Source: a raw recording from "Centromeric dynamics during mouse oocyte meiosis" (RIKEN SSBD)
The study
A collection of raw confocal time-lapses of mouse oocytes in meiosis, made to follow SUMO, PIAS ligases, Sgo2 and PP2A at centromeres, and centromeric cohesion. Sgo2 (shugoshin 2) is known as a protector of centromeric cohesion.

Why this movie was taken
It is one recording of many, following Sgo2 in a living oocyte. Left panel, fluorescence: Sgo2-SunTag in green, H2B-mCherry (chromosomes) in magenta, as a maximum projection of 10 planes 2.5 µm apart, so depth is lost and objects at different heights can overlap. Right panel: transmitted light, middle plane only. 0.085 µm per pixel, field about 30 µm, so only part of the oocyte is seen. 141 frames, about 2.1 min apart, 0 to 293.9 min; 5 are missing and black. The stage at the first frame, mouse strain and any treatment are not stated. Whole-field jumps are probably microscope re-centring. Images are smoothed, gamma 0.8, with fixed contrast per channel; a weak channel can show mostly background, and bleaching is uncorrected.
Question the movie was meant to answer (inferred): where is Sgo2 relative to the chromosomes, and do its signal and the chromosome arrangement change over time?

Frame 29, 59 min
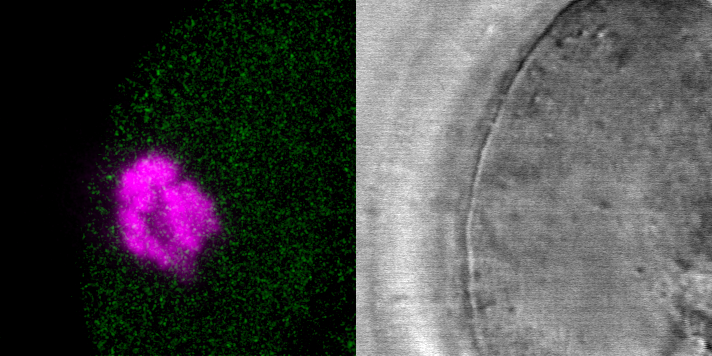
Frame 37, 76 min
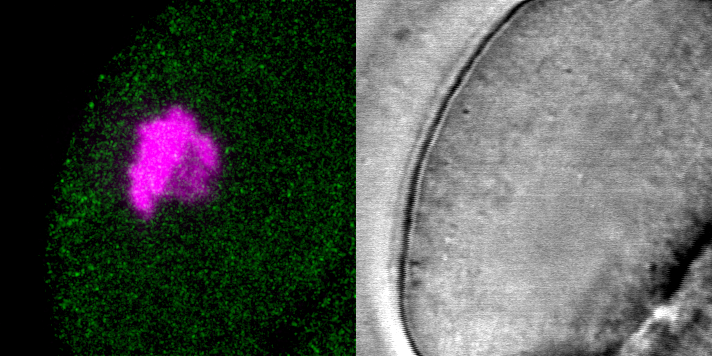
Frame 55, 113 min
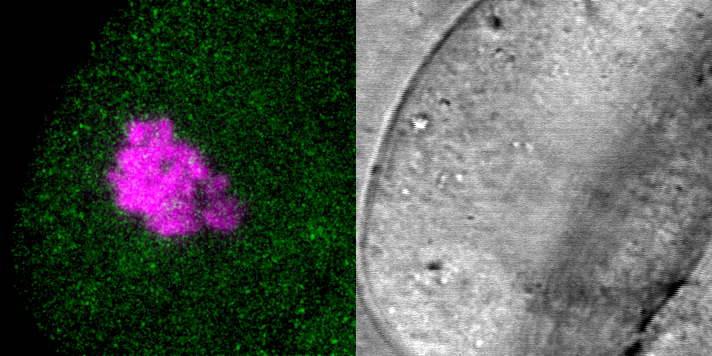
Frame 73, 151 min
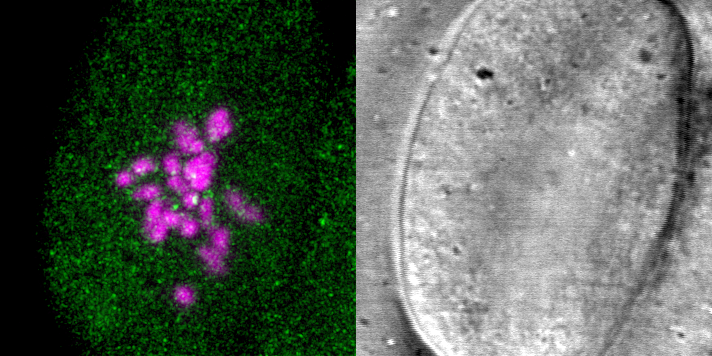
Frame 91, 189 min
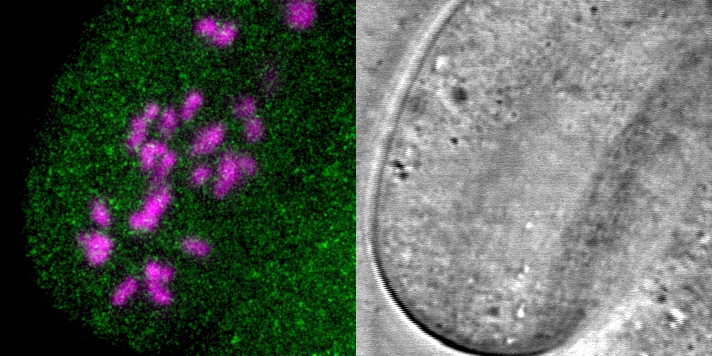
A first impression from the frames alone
Sgo2 returns abruptly in the probable polar body as its clustered chromosomes individualise. Seen: no convincing foci while the chromosomes are packed. Foci appear by 118 min, when arms first protrude, and are plentiful by 126-132 min, mainly where chromosomes touch. The return within a few frames rules out bleaching as the sole cause of the earlier absence. Known: shugoshin binding depends on centromeric kinases such as Bub1. Inference: one rise in M-phase kinase activity may both loosen the chromosomes and reload Sgo2, in a compartment usually assumed to be passive. Unpacking could instead simply reveal weak foci.

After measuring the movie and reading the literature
Polar body briefly regains Sgo2 after meiosis I
In two of two polar bodies followed from the first meiotic division, the chromosomes lost the cohesion protector Sgo2 and regained it roughly an hour and a half later, as the egg's own chromosomes do, after which the polar-body signal faded.

The tests that could settle cause (kinase reporter or inhibitor, centromere marker, per-plane intensity) cannot be run on these projections, and my earlier claim that Sgo2 returns before chromosomes loosen did not survive re-measurement.

What remains is the event. At anaphase I, Sgo2 leaves the chromosomes. In L25 the camera stays on the set in the first polar body, beside a larger cell whose own Sgo2-positive set appears later. While that set is packed, foci equal the cytoplasmic control (1.8 vs 2.1) and integrated excess is nil (-20±15). At frames 57-66 there are 16 foci against 2.9, and excess +182±37. The rise takes three or four frames.

Packing alone does not explain the absence. A cluster of nearly equal area and solidity soon after anaphase (frame 21) has no foci above control, while frame 57 has twelve; separated anaphase chromosomes (frame 17) have few. In L18 and L1, signal returns when the mass has expanded only 3-8% and 10-16%. In L25 and L24, however, it had expanded 40-50% first, so the two changes are close in time but in no fixed order, and the first reader's coupling is only partly supported. Projection and smoothing could hide weak foci, but cannot readily create an abrupt rise over same-frame controls in 4 of 4 tracked sets.

Loss and reload were watched in 2 of 2 tracked polar bodies (L25, L18) and 2 of 2 tracked eggs (L1, L24), roughly 76-113 min after anaphase. Polar bodies of L1 and L24 came into view later. L1's carries weak foci in 7 of 7 early frames (13.7 vs 3.8) and fewer later (5.1 vs 2.9; 5 of 9 frames), while its egg keeps 25 vs 2.4. L24's is weakly above control in 16 of 17 frames, then not (6 of 12). Bleaching contributes, since L1 egg foci also dim by about a quarter, and polar-body foci start nearer threshold.

Mechanism is inference. Sgo2 localisation needs Bub1 and Mps1 in oocyte meiosis I, so returning M-phase kinase activity is natural, but nothing here measures it; a refilled Sgo2 pool is a serious alternative because cytoplasmic green recovers first in L25 and L24.

The nearest opened paper, on fixed spermatocytes, already describes SGOL2 loss and interkinesis reloading. The probable source, Ding 2018, could not be opened and likely shows the oocyte cycle. What I did not find in print is the polar body's reload and fading: a modest new case from few cells.

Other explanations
1. Unpacking reveals foci. FOR: L25 and L24 clusters expand 40-50% before foci. AGAINST: matched-shape test and frame 17; little prior expansion in L18 and L1; no integrated excess before. About 5%.
2. Focus, depth or projection. Maximum projection of planes 2.5 µm apart with smoothing can hide weak foci and raise background, but control spots in the same frame go through the same processing, H2B stays bright, and 4 of 4 sets agree. A per-plane measurement cannot be run: only projections exist. About 5% as sole cause.
3. Refilled Sgo2 pool rather than regulated binding. FOR: cytoplasmic green rises for about 60 min before reload in L25 and L24. AGAINST: flat or falling in L18 at reload. About 25% as main driver.
4. Bleaching. Cannot cause an absence that reverses. Contributes to later decline: L1 egg top-10 focus intensity also falls, 149 to 107. But L1 egg foci stay at 25.4 vs 2.4 control while polar-body foci go from 13.7 vs 3.8 to 5.1 vs 2.9. Since polar-body foci start weaker, bleaching plus threshold could exaggerate the loss.
5. Loosening drives loading: not excluded for L25 and L24; unlikely for L18 and L1. About 10%.

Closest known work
Nearest opened: PMC2652116, fixed mouse spermatocytes; SGOL2 disappears at telophase I/early interkinesis and reloads during interkinesis. Same: loss then reload. Differs: male, fixed, nuclei reform, no polar body.
PMC12436617 (opened): mouse oocytes; says cohesion at the transition may depend on undetectable Sgo2 or SUMO, citing Ding 2018. No polar-body course in passages read.
PMC8629431 (opened): mouse oocytes; SGOL2 high near kinetochores from MI to TI and pericentromeric in MII. The high level to TI differs from the loss seen here (tagged, overexpressed reporter).
PMC5612927 (opened): Bub1/Mps1 needed for Sgo2 localisation in meiosis I.
PMC8013787 (opened): mNeonGreen-Sgol2 in mouse oocytes; nothing on polar-body reload in passages read.
Ding 2018: not opened.
Left as new: reload and later fading in the polar body.

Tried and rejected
- Withdrawn after re-checking: 'reloading precedes loosening'. The earlier L1 minimum area (62.7 µm2) left out the frames just before reload; the true local minimum is 54.0, so L1 had expanded 10-16% at onset. L25 and L24 expanded 40-50% first. Only L18 (3-8%) fits.
- Pure unmasking rejected.
- 'L1 polar body never reloads' (impression) rejected: foci exceed control in 7 of 7 frames 46-57 (13.7 vs 3.8); 5 of 9 late frames (5.1 vs 2.9), so some late foci persist.
- L24 polar body 'marginal' revised: above control in 16 of 17 frames 56-72, but weakly (6.2 vs 2.9); 0 vs 2.1 at frame 60; 6 of 12 late frames (4.1 vs 4.8).
- Different onset criteria disagree by 2-6 frames in L25, L18 and L24.
- Not runnable: per-plane intensity, centromere marker, kinase reporter or inhibitor, bleaching correction.
- A check returned no output and was replaced.
- Searches on polar-body Sgo2/kinase found no match.

